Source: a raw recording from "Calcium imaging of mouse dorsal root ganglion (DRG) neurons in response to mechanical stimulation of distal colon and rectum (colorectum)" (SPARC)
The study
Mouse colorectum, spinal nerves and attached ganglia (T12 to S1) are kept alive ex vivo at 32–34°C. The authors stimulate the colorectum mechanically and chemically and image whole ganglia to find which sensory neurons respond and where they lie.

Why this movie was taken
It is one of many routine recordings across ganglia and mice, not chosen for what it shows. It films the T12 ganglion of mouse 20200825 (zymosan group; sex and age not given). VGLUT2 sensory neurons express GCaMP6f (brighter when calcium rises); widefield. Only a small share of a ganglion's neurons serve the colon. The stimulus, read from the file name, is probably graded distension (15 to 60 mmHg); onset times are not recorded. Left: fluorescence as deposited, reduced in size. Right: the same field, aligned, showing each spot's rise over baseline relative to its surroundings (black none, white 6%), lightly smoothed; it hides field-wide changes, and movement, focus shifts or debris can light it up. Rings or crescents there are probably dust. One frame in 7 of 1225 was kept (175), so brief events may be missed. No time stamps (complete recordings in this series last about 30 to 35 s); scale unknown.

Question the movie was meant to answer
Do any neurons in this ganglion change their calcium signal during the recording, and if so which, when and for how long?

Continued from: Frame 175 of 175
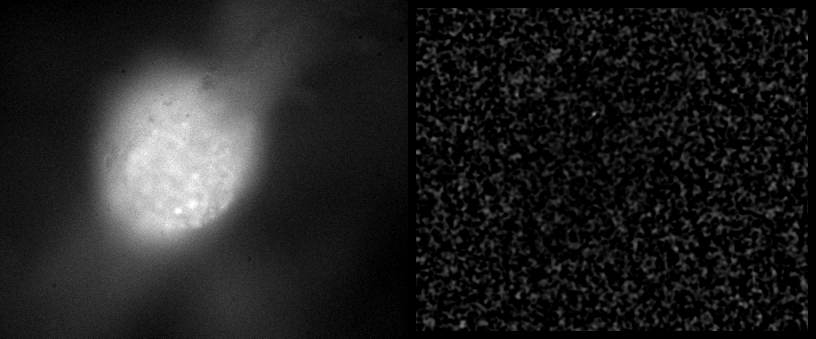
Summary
The T12 ganglion houses sensory somata whose peripheral axons carry signals from the gut and other tissues. Spikes reaching a soma open voltage-gated calcium channels and brighten GCaMP6f; pumps and internal stores then remove the calcium. In this movie most neurons stayed at rest, and a few marginal somata remained steadily bright without evident firing. Times assume a 30–35 s recording. A site at the margin rose weakly from frame 10, strengthened at 24–33 and faded by 38 (about five seconds). One visible soma brightened for about a second (49–54). At frame 71 two sites rose together: one just inside the margin beside the bright somata, which stayed raised with one dip until 97 (about five seconds) and returned briefly at 100–102, and one opposite, which faded by 76. The opposite site rose again at 108–133 (about five seconds) and weakly at 154–160. Seconds-long plateaus with declines fit spike trains followed by calcium clearance. The recording ended quiet.

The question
Probably yes, for a few neurons. The best-supported rises are beside the bright somata (frames 71–97), opposite them (71–75, 108–133, weakly 154–160) and in the visible soma (49–54); the marginal site (10–37) is less secure, because the ganglion was also shifting. The raw fluorescence rises at the same sites by about 2–3%, too little to see by eye, and most other places never show as large a change. Apart from the one visible soma, the rises are round but about twice as wide as an in-focus cell, so their sources are probably out of focus and cannot be named. Patches stretched along the edge (64–72, 137–140, and the broad one after 140) are better explained by movement. Slow local focus change is not fully excluded for any blurred site. No broad recruitment was detected, but field-wide changes are hidden in the map. Without onset times, no rise can be tied to distension.

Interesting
First, three blurred sites were each raised for about five seconds. In an earlier study using a similar preparation, graded distension was delivered in 5 s steps, and low-threshold afferents responded at all four pressures (PMC6513768). If the same protocol was used here, each cell might have followed one step, but their onsets are unevenly spaced and each had only one long episode, so spontaneous bouts fit too. Confidence is low; a synchronised pressure trace and repeated trials would decide.

Second, a companion recording of the same ganglion, apparently at another focal layer, showed a single clear rise at a different place and none at these sites. Either each layer reveals different cells, or these cells do not respond reliably from trial to trial. Confidence is moderate that the sites differ, low on why; imaging several depths at once during repeated distension would test it.

Third, most candidates lay near the margins. DRG cell bodies are most densely packed in the outer region (cat histology, PMC11475779), so active cells might be found there, yet sloping edges are also most sensitive to movement. Confidence is low; optical sectioning with a calcium-insensitive red marker, plus colonic retrograde tracing, would separate these.

